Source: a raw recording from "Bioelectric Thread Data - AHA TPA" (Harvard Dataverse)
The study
The authors make fibrin threads seeded with human iPSC-derived cardiomyocytes, meant to carry excitation between pieces of heart tissue. This part of the collection tests stitching such threads into one isolated, Langendorff-perfused healthy rat heart, which received three sutures in turn and was optically mapped in repeated trials.

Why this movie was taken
It is one of the trials without a suture ("before suturing" is inferred from the log), so no human cells should be present. The left ventricle is filmed, stained with the voltage dyes di-4-ANEPPS and RH237. Four panels show one field: raw grey at left, change at right (black-purple-orange-pale yellow). Top: long-wavelength camera, -dF/F 0-2.5%, bright = depolarised, much affected by motion. Bottom: green camera, dF/F 0-6.1%; heart-wide brightening here would be voltage, not calcium. Camera order is inferred. There are 409 frames of 5 ms (averaged from 1 ms frames), 0-2.04 s, the whole recording. No stimuli are on the trigger channel. Change is against a running 0.4 s baseline, lightly smoothed and damped in dim areas. Motion is uncorrected, so flicker at edges and texture may be movement; glow beside tissue may be scattered light. Scale and use of a contraction blocker are not recorded.

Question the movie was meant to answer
What electrical activity, if any, does the unpaced ventricle show before suturing, when and where, and can it be told apart from motion?

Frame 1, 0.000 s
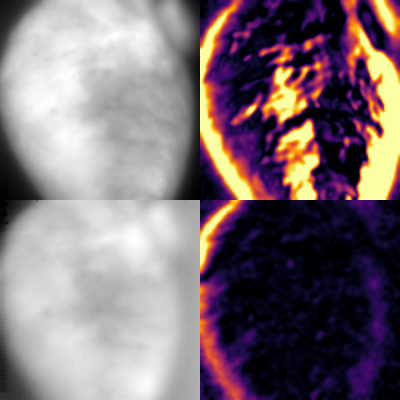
The left ventricle of an isolated rat heart is kept alive by Langendorff perfusion, which sends oxygenated solution through its coronary arteries. The sinus node normally sets its rhythm. Impulses pass through the AV node and Purkinje network, then from myocyte to myocyte through gap junctions, and sodium current fires each action potential. In other rat hearts this wave crosses the ventricular surface in roughly 10-20 ms, only a few frames here, and calcium release then drives a slower contraction. The membrane dyes should report depolarisation as a long-wavelength fall and a green rise, so a true beat should appear in both change maps across continuous muscle. With no pacing and probably no suture, the movie asks what the native ventricle does by itself.

At this moment the ventricle shows no convincing heart-wide depolarisation. The green map is almost silent over the muscle, while the long-wavelength map breaks into sharp patches that run along surface texture, with strong bands at both margins. That pattern fits a wall displaced from its average position better than an excitation wave. One frame cannot say whether contraction or a passive sway displaced it, and a weak voltage signal could be hidden beneath the motion.

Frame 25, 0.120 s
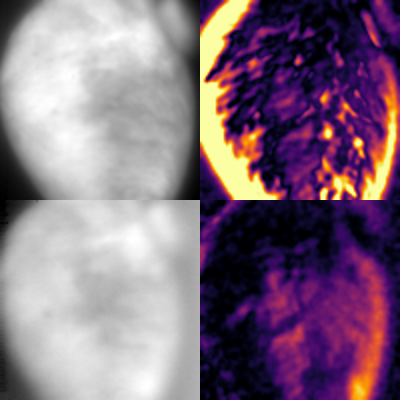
The ventricle now begins an unpaced depolarisation, and a neighbouring chamber fires first. At 0.070 s the lobe beside the upper right ventricle shows a compact green rise with long-wavelength brightening, while the ventricle stays dark. The raw light rises in one camera and falls in the other, which voltage does and a shift of tissue should not, so this lobe is probably an atrial appendage depolarising. The ventricle follows 50 ms later, a plausible AV-conduction delay, since the PR interval in anaesthetised rats is about 60 ms (PMC8016255).

Between 0.115 and 0.120 s green signal rises diffusely in muscle between the centre and the right margin, at mid to lower height, with a fainter lift toward the centre; the opposite side stays dark. A faint diffuse lift appears in the long-wavelength map over the same muscle, the paired change expected of voltage. Sodium current would explain the speed. The brighter band low on the right rim was already there at 0.115 s and belongs to movement: the wall had been sliding sideways since about 0.030 s, fading the long-wavelength patches. Some central green patches share that texture, so they are less secure.

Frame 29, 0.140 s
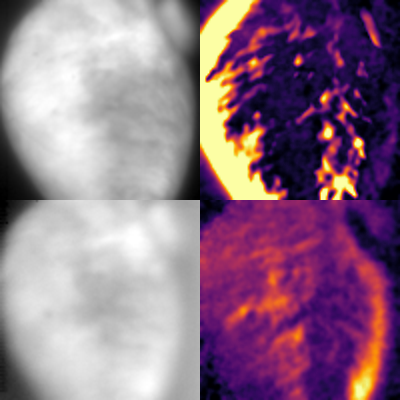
The ventricle fires one rapid, unpaced action potential, confirming the depolarisation suspected at 0.120 s. By 0.125 s the green signal jumps over the central muscle and the side near the right margin while the opposite flank lags, its outer edge still dark; that flank peaks at 0.130 s. The last muscle to fire therefore follows within about 10 ms, too fast for contraction. Such broad early activation may reflect Purkinje delivery from inside the wall, but 5 ms frames cannot locate the origin.

Early-activated muscle is already fading at 0.130 s, and by 0.140 s the signal has dropped nearly everywhere, later on the late-activated flank. Rat epicardial myocytes are known to repolarise early through strong transient outward potassium current, which probably explains this.

The long-wavelength map lifts diffusely in step, peaking near 0.125 s on the early side and slightly later opposite, while its sharp patches stay put. This paired change argues for voltage. The persistent lower right edge is less certain and may include motion.

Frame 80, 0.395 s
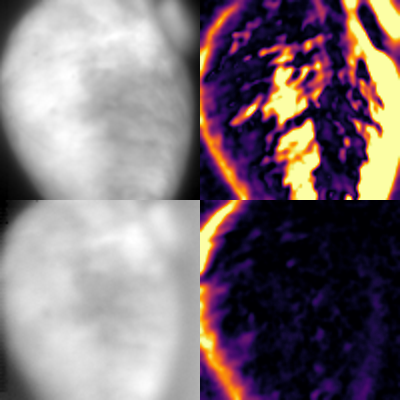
The ventricle repolarises, twitches slightly, and is then preceded by another atrial signal. Green signal falls to half its peak in about 15 ms and is nearly gone 45-50 ms after onset, close to isolated rat epicardial myocytes (half in about 10 ms, 90% in 46 ms, PMC2862027). The remaining central patches and right rim at 0.180 s are probably displacement.

A small, brief shift of the wall away from the lobe peaks at 0.155 s, 35 ms after depolarisation began. Both cameras see it in the same direction, so it is movement rather than voltage, and its delay fits calcium-driven contraction.

A larger sideways sway follows its own course. The wall slides left from about 0.180 to 0.345 s and is returning by 0.395 s, as long-wavelength change leaves one margin for the other and green change does the reverse, whereas voltage would brighten both maps together. Its turning points have no clear tie to the beat, and passive swinging is possible.

At 0.350 s the probable atrial appendage brightens again in both maps for about 10 ms while the ventricle stays dark. If AV conduction is intact, a second ventricular beat should follow in about 50 ms.

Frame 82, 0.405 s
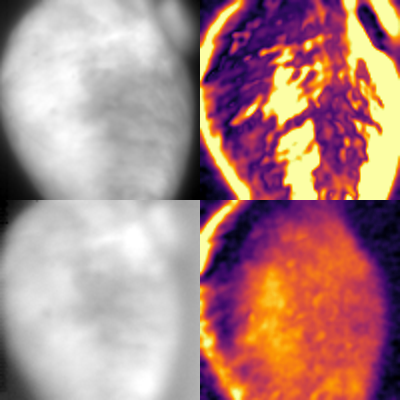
The ventricle fires a second unpaced action potential, about 0.28 s after the first, a rate near 214 beats per minute, and 50 ms after the atrial signal at 0.350 s. The first beat had the same lead, so this looks like sinus-type rhythm conducted through the AV node, although two beats do not establish it. Green signal first rises faintly at 0.400 s in the muscle near the right margin, at mid to lower height. By 0.405 s nearly all the muscle is depolarised, most strongly in the centre, while the flank beside the left margin lags. The long-wavelength map lifts diffusely in the same order as its sharp patches stay nearly fixed, so this is voltage on a wall that is only swaying slowly.

The early right and late left sides match the first beat, suggesting that both used the same route. That would suit Purkinje delivery from within the wall; a repeating ventricular focus would look similar on this surface but would not explain the atrial lead. The spread is too fast here to locate its source.

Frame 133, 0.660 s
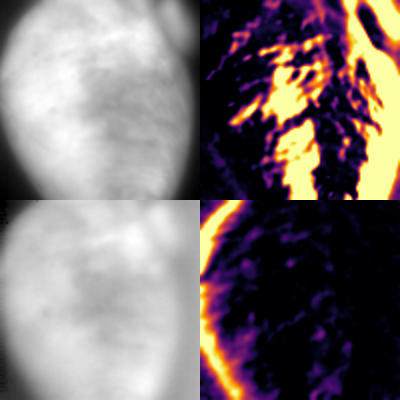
The ventricle completes its second action potential and returns to electrical quiet. The diffuse green signal is gone from most muscle by 0.450 s, so repolarisation took under about 50 ms, as brief as in the first beat. A small twitch away from the atrial lobe again peaks at 0.440 s, 40 ms after onset, the same delay as before, so weak contraction accompanies each beat so far.

The wall's larger sway continues without new ventricular excitation. It moves right until about 0.510 s, then slides back left through 0.660 s, again with opposite rim changes in the two maps. A faint central long-wavelength haze appears at 0.450 and again at 0.575 s as the wall passes mid-position; the later one has no green partner and is probably motion. The leftward return comes later after this spike than after the first, so the sway is loosely tied to voltage at best and may include perfusion pulsation or passive swinging.

At 0.620 s the probable atrial appendage fires for a third time while the ventricle is dark, 0.27 s after its previous signal. The ventricle is still quiet at 0.660 s, so the impulse would now be delayed in AV conduction.

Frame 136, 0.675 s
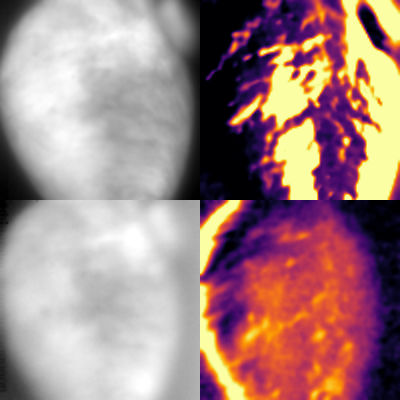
The ventricle fires a third unpaced action potential about 0.27 s after the second, and again 50 ms after the atrial signal, at 0.620 s. The near-equal intervals (0.28, then 0.27 s) and the repeated atrial lead support sinus rhythm conducted to the ventricle at roughly 220 beats per minute, although no ECG is available and the sinus node itself is not in view.

The muscle is quiet at 0.665 s. At 0.670 s a faint diffuse green rise appears at mid to lower height near the right margin, and by 0.675 s most of the surface is depolarised except a strip along the left flank. The long-wavelength map lifts over the right and central muscle too, while its patches and both rims barely change, so this is sodium-driven depolarisation, not the sway.

The repeated early site is probably where excitation first breaks through to the surface. If the field is about a centimetre wide, this spread outpaces ordinary cell-to-cell conduction, favouring broad Purkinje-fed arrival from within the wall over a small surface focus.

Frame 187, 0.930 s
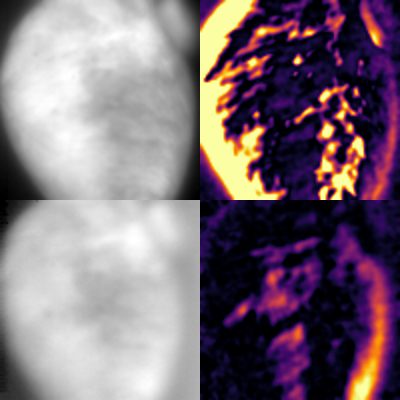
The ventricle ends its third action potential and stays electrically quiet. Diffuse green signal has left the muscle by 0.720 s, so repolarisation again takes under about 50 ms. A small twitch peaks at 0.710 s, 40 ms after onset, keeping step with voltage as contraction should. At 0.930 s no new ventricular depolarisation has begun: the green patches follow surface texture and the right rim. The thin central long-wavelength haze also appeared at 0.845 s without a diffuse green partner, so it is probably motion.

The larger sway does not keep step. The wall lies left near 0.695 s, slides right to about 0.885 s, and is easing back by 0.930 s. It reaches each extreme about every 0.34-0.38 s, whereas action potentials come every 0.27-0.28 s. Swinging on the cannula or pulsation of the perfusion is therefore more likely for this movement than contraction.

At 0.895 s the probable atrial appendage fires for the fourth time, 0.275 s after the last, while the ventricle remains at rest. The signal is superimposed on a lobe already brightened by motion, but both maps jump together within one frame.

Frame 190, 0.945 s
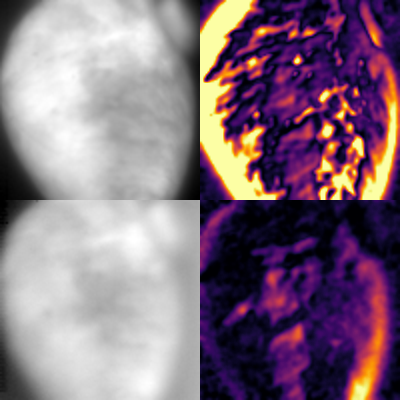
The ventricle is probably starting a fourth unpaced action potential. Myocytes in the central-to-right muscle at mid to lower height, the site that led the previous two beats, show a faint diffuse green rise at 0.945 s that was absent at 0.940 s, while the left flank stays dark. The rise comes about 0.275 s after the third beat's first sign, when a regular pacemaker should fire. One weak frame is only an onset, so a wider jump across the muscle must confirm it.

The wall is also sliding back leftward: the right rim brightens steadily in the long-wavelength map from 0.930 s, and the left rim follows in green. The central long-wavelength haze grows gradually from 0.935 s, before the green rise, so it is mostly motion and weak evidence for voltage here. If confirmed, this beat starts with the wall leaving its right extreme, whereas the third began with it to the left, further supporting a movement not locked to excitation.

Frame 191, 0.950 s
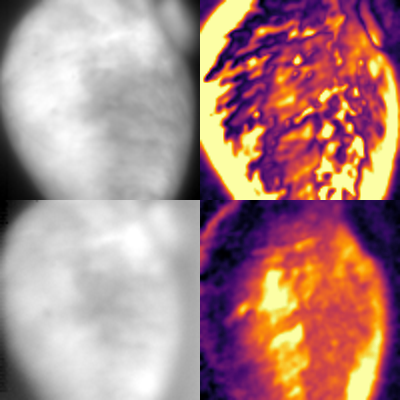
The ventricle fires its fourth unpaced action potential, confirming the onset suspected at 0.945 s. Within 5 ms, green signal jumps across the central and right muscle and fades gradually toward the left flank, which is still dark; muscle at the top of the field is only weakly lit. The long-wavelength map lifts diffusely over the same central and right muscle while its sharp patches and rims barely shift, so this sudden paired step is voltage, unlike the slow haze before it. The two brightest central green areas were already raised by motion, so they are probably motion plus voltage rather than a focus.

First signs now fall 0.28, 0.27 and 0.275 s apart, close to 218 beats per minute, as expected of a steady pacemaker, probably the sinus node. The right-before-left order recurs although the wall's position differs from the third beat, so it is unlikely to be a motion effect and probably reflects one repeated activation route.

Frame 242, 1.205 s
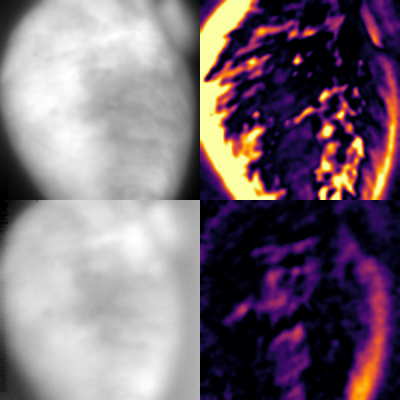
The ventricle finishes its fourth action potential and rests electrically. By 0.990 s, 40 ms after the spike, only a faint diffuse green haze remains over the muscle, and it is gone by 1.035 s. The wall passes the same mid-position again at 1.160 s, where the long-wavelength map looks almost identical but the green between the patches is darker. The haze at 0.990 s is therefore probably the last of repolarisation, while the central long-wavelength brightness shared by both moments is motion.

A small twitch at 0.985 s again follows the beat's first sign by 40 ms, so contraction is present but slight. The larger sway reaches its left extreme near 1.075 s and then moves right by 1.205 s without ventricular excitation. That is about 0.38 s after the previous left extreme, so it keeps its own slower period, as expected of swinging on the cannula or perfusion pulsation.

The probable atrial appendage fires for the fifth time at 1.170 s. No fifth ventricular depolarisation is visible at 1.205 s, where green follows only texture and the right rim; with the same AV delay it would come at about 1.22 s.

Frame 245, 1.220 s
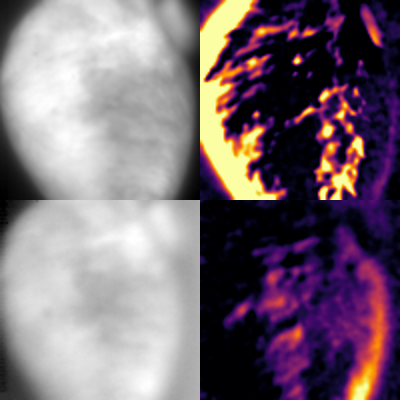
The ventricle is very probably starting a fifth unpaced action potential, on schedule. Myocytes between the centre and the right margin, at mid to lower height, show a diffuse green rise at 1.220 s that was absent at 1.215 s, while the left flank stays dark. A faint long-wavelength haze appears with it just inside the right margin. Motion was dimming that map there and clearing its central haze, so this small reversal is better evidence for voltage than the fourth beat's onset offered. It is still one weak frame, and the spread across the muscle has yet to show.

First signs are now 0.28, 0.27, 0.275 and 0.275 s apart, strengthening the case for a steady pacemaker, probably sinus, and the same early side suggests an unchanged route. The wall is still sliding rightward, as the right rim fades in the long-wavelength map and brightens in green; the fourth beat began as it slid left. Excitation thus again meets the swing at a different phase.

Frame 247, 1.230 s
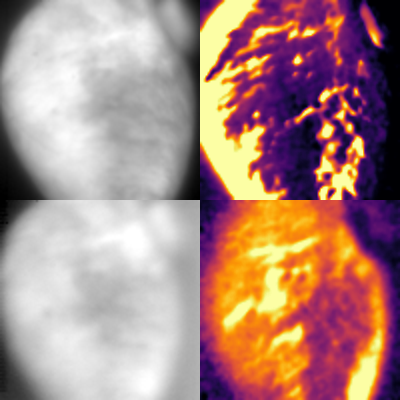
The ventricle fires its fifth unpaced action potential, confirming the onset at 1.220 s, and excitation crosses the visible surface within about 10 ms. At 1.225 s, green signal has jumped over the central and right muscle, fading smoothly toward the dark left flank and weaker at the top. By 1.230 s the left flank and top are depolarised too. The long-wavelength map follows the same order, lifting first on the right and centre, then toward the left and top, while its sharp patches and rims hardly move. A travelling change matched in both maps is voltage, not the swing.

Early-activated muscle between the centre and right margin is already dimming at 1.230 s as later muscle brightens. Myocytes there have probably begun early repolarisation through transient outward potassium current, as suggested for the first beat. The repeated sequence, leftward and upward, fits one stable route, probably Purkinje-fed. An atrial signal has come 50 ms before each of the five beats, so a regular focus within the ventricle is unlikely.

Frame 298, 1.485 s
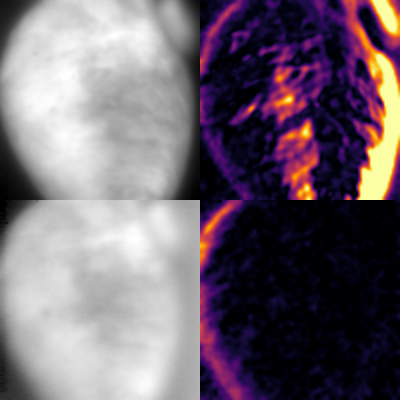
The ventricle completes its fifth action potential and stays electrically quiet. By 1.270 s, 40 ms after the surface was fully depolarised, the diffuse long-wavelength lift is gone between the patches and green has fallen to a weak, textured residue and the right rim. Repolarisation is again brief, as expected of rat myocytes with strong early outward potassium current. The residue fades as the wall moves, so it is probably mostly motion.

The small twitch peaks at 1.260 s, 40 ms after onset as in earlier beats, and is the movement most likely to be contraction. The larger sway peaks rightward at nearly the same moment, lies left by 1.400-1.440 s and is easing back by 1.485 s. That agreement is chance: four beat intervals and three swings each take about 1.1 s, so the two rhythms come back into step, while the beats between met other phases.

At 1.450 s the probable atrial appendage fires for the sixth time while ventricular green is dark. It is still dark at 1.485 s; with the same 50 ms delay the ventricle should fire near 1.50 s.

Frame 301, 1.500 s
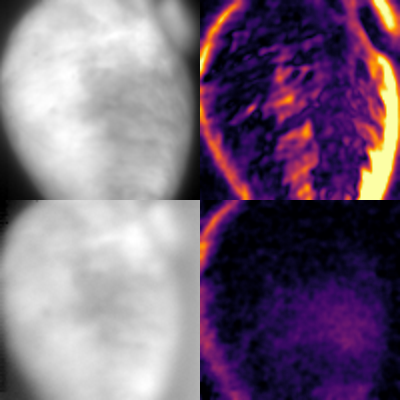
The ventricle begins a sixth unpaced action potential, about 0.28 s after the fifth. Green change is still dark across the muscle at 1.495 s. By 1.500 s, myocytes from the centre to near the right margin have depolarised at mid to lower height, most strongly toward the right, while the top and left flank stay dark. The long-wavelength map lifts faintly between its patches over the same muscle, so this is voltage, although full spread is not yet seen.

This onset is the least confused by motion, because the green map carried almost no texture there beforehand; only the slow rim changes show the wall easing rightward. A separate green lift at the lower border, with dimmer muscle between, hints at more than one surface breakthrough. That would fit Purkinje delivery from within the wall, but uneven dye could look similar. Six onsets at 0.27-0.28 s intervals, near 217 beats per minute, keep a regular pacemaker, probably sinus, as the best explanation.

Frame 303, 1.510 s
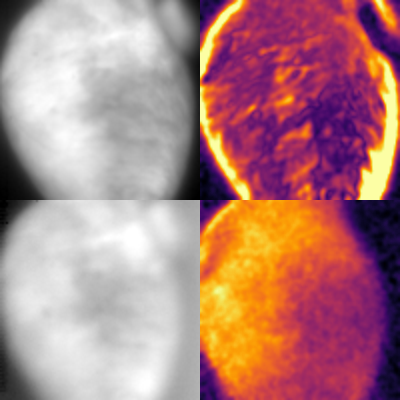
The ventricle fires its sixth unpaced action potential, confirming the onset at 1.500 s, and excitation again reaches nearly all the visible surface within about 10 ms. At 1.505 s the central and right muscle is depolarised while the left flank is dark; by 1.510 s the flank and top have fired. The strongest green signal moves from the centre to the left flank as muscle near the right margin falls well below its peak, though not yet to rest. The long-wavelength map repeats this order between nearly fixed patches, so a crest of depolarisation is travelling with early repolarisation close behind, probably through transient outward potassium current.

The central green maxima of the fourth beat recur here with almost no prior texture, so they were probably more voltage than I allowed. The lower-border lift has merged with its neighbours, leaving a second breakthrough unproven. The same route recurs, still probably Purkinje-fed.

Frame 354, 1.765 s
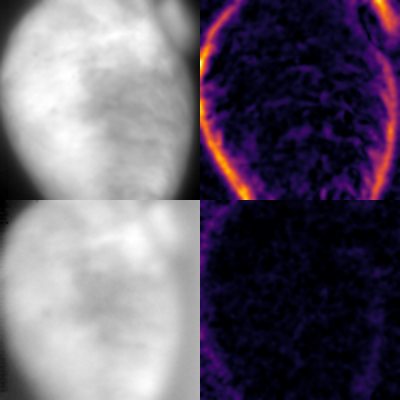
The ventricle completes its sixth action potential, and the neighbouring chamber fires again before the next ventricular beat. By 1.550 s the muscle keeps only a faint, textured green residue, so repolarisation is again brief, and the small twitch peaks at 1.540 s, 40 ms after onset. The ventricular green map is dark by 1.680 s and still dark at 1.765 s.

At 1.720 s the lobe beside the upper right ventricle shows its seventh compact green rise, with long-wavelength brightening, and this has gone from green by 1.735 s. The raw light rises in one camera and falls in the other, as voltage requires, so movement of the lobe is an unlikely cause. The lobe is probably an atrial appendage, now firing with far less motion to confuse it. Each of the six earlier signals led a ventricular beat by 50 ms, a constant delay expected of AV conduction, so the next beat is due near 1.770 s.

The sway has nearly collapsed. The wall peaks rightward near 1.600 s at about a third of its earlier excursion and drifts back slowly, which suits passive swinging better than a steady pump.

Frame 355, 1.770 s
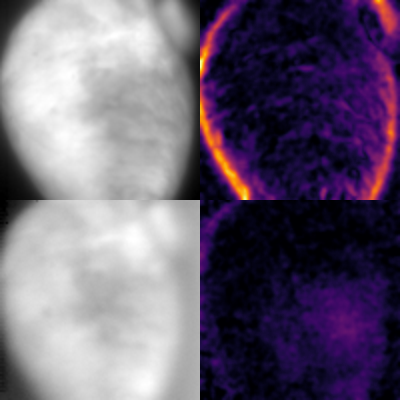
The ventricle begins a seventh unpaced action potential, about 0.27 s after the sixth. Myocytes between the centre and the right margin, at mid to lower height, show a diffuse green rise at 1.770 s that was absent at 1.765 s, with a weaker lift toward the lower centre; the top and left flank stay dark. The long-wavelength map lifts over the right half of the same muscle while its rims hardly change, so this is voltage, although full spread is not yet seen. The lower border near the right margin lifts again as at the sixth onset, still an unproven second breakthrough.

The beat follows the probable atrial signal at 1.720 s by 50 ms. All seven onsets now have an atrial signal at that lead, within one 5 ms frame, and atrial and ventricular intervals vary together between 0.27 and 0.28 s. This is the pattern of one-to-one AV conduction, so the ventricle is almost certainly being driven from above, probably by the sinus node. Seven onsets average 0.275 s apart, about 218 beats per minute; other isolated rat hearts in sinus rhythm beat at about 4 Hz (PMC3984226).

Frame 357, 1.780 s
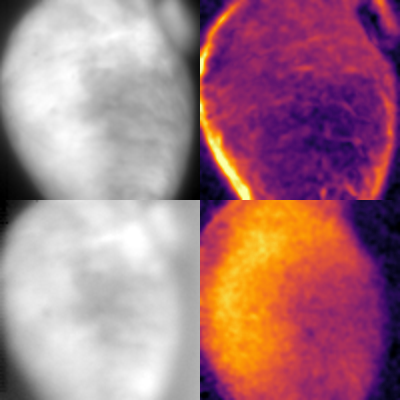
The ventricle fires its seventh unpaced action potential, confirming the onset at 1.770 s, and again activates nearly all its visible surface within about 10 ms. At 1.775 s the central and right muscle is depolarised while the left flank and far upper left stay dark; by 1.780 s both have fired. The strongest green signal now forms an arc along the left flank and across the top, curving around dimming muscle at the early site. Excitation therefore spreads upward as well as leftward. The long-wavelength map shows the same order, including the early dimming, which probably reflects transient outward potassium current.

The probable atrial lobe stays nearly dark in green throughout this beat, with only a faint lift that scattered ventricular light could explain. Its signal at 1.720 s was thus separate from ventricular firing. That supports an atrium that fires first and has recovered by the time the ventricle is excited.

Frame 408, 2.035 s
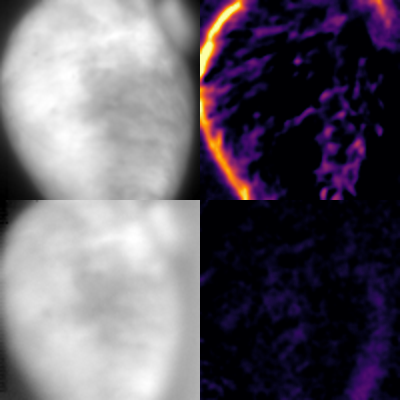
The ventricle completes its seventh action potential and rests electrically through 2.035 s. A twitch at 1.810 s again follows onset by 40 ms. By 1.820 s only a faint diffuse green residue remains, and it is almost gone by 1.865 s, so repolarisation is again brief. At 2.035 s green shows weak texture and the right rim but no onset at the usual site.

The probable atrial lobe is dark at 1.990 s but fires at 1.995 s, brightening in both maps for about 10 ms while the ventricle stays dark. This is its eighth signal, 0.275 s after the seventh. With the usual 50 ms delay the ventricle should fire near 2.045 s, just too late to film. Seven conducted beats and an eighth atrial signal on schedule make a regular ventricular focus unlikely.

The wall is near mid-position at 1.820 s, slightly left at 1.910-1.950 s and right of centre by 2.035 s. The leftward extreme, near 1.930 s, comes about 0.5 s after the previous clear one and is only about a quarter as large as the widest. My roughly steady 0.34-0.38 s period no longer holds, which weakens a steady pump explanation and favours irregular swinging on the cannula.

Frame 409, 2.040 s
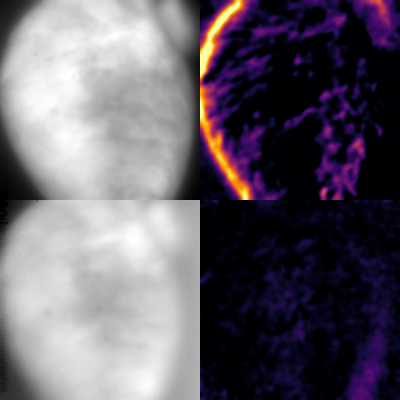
The ventricle stays at electrical rest as the recording ends, and no eighth action potential has visibly begun. Myocytes at the usual early site, between the centre and the right margin, remain dark in green. The faint haze nearer the centre is no larger than the flicker between neighbouring frames, and the long-wavelength map is almost unchanged. The impulse that began in the atrium at 1.995 s is probably still in AV conduction, because the next beat is due near 2.045 s.

Over the whole movie, the unpaced ventricle fired seven times, about 0.275 s apart, each time 50 ms after a signal in the probable atrial appendage. Each beat began on the same side and crossed nearly all the visible muscle within about 10 ms. That speed, the repeated order and the matching lift in both maps separate voltage from wall movement. The movement has two parts: a small twitch 35-40 ms after each onset, probably contraction, and a larger sway with its own timing. Sinus drive through the AV node and Purkinje network is the best explanation, and a regular ventricular focus is now unlikely.

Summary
The isolated rat left ventricle is kept alive by perfusion and beats without pacing. It depolarises seven times, with first signs at about 0.120, 0.400, 0.670, 0.945, 1.220, 1.500 and 1.770 s. The mean interval is 0.275 s, near 218 beats per minute. A lobe beside the upper right ventricle, probably an atrial appendage, fires 50 ms before every beat (0.070, 0.350, 0.620, 0.895, 1.170, 1.450 and 1.720 s) and again at 1.995 s, as expected of sinus rhythm with one-to-one AV conduction. In each beat, myocytes between the centre and the right margin, at mid to lower height, lead; the left flank and top follow within about 10 ms. Sodium current and gap-junction coupling would drive this wave, probably helped by Purkinje delivery, and outward potassium current would end it. Signal halves in about 15 ms and is mostly gone within 45-50 ms, leaving quiet muscle, as at 0.660, 1.205 and 2.040 s. A small twitch follows each onset by 35-40 ms, probably contraction. A larger sideways sway keeps its own slower timing, about 0.34-0.38 s, and shrinks after 1.5 s. No eighth ventricular beat begins before the recording ends.

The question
The movie answers it well for presence and timing, and fairly well for source. The unpaced ventricle fires seven regular, nearly surface-wide action potentials. Voltage is recognised by a sudden, diffuse lift in both maps, in the same order, while texture and rims stay nearly fixed (1.220-1.230, 1.500-1.510 and 1.770-1.780 s). Motion is slower, follows texture and rims, and shifts the two maps oppositely (compare 0.660 with 1.205 s). The constant atrial lead makes sinus drive the best explanation and a regular ventricular focus unlikely, although the sinus node is not in view. Weak local voltage and late repolarisation remain hard to separate from motion. Absence of a suture is inferred from the log.

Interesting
First, the probable atrial appendage fires 50 ms before each of seven beats, within one frame, and an eighth time with its ventricular beat due just after the end. Raw light changes oppositely in the two cameras, so I am confident it is voltage; the lobe's identity is probable. In the paced trial 005 its signals mostly follow the stimulus by about 75-80 ms, perhaps by backward conduction. An atrial electrogram with AV-node block would test it.

Second, excitation repeatedly appears on one side and spreads left and upward, which could mark a fixed Purkinje breakthrough. I am confident of the order, not the cause. Activation maps from the original 1 ms frames, with atrial pacing, would help.

Third, early-activated muscle dims within about 5-10 ms, while later muscle still brightens (1.230, 1.510, 1.780 s). Signal halves in about 15 ms, close to the 10 ms of isolated rat epicardial myocytes, which carry dense transient outward potassium current (PMC2862027). The dimming is clear, the mechanism a guess; averaging, smoothing and scattered light also shape it. Motion-corrected traces, before and after 4-aminopyridine (which blocks that current, though not selectively), would help.

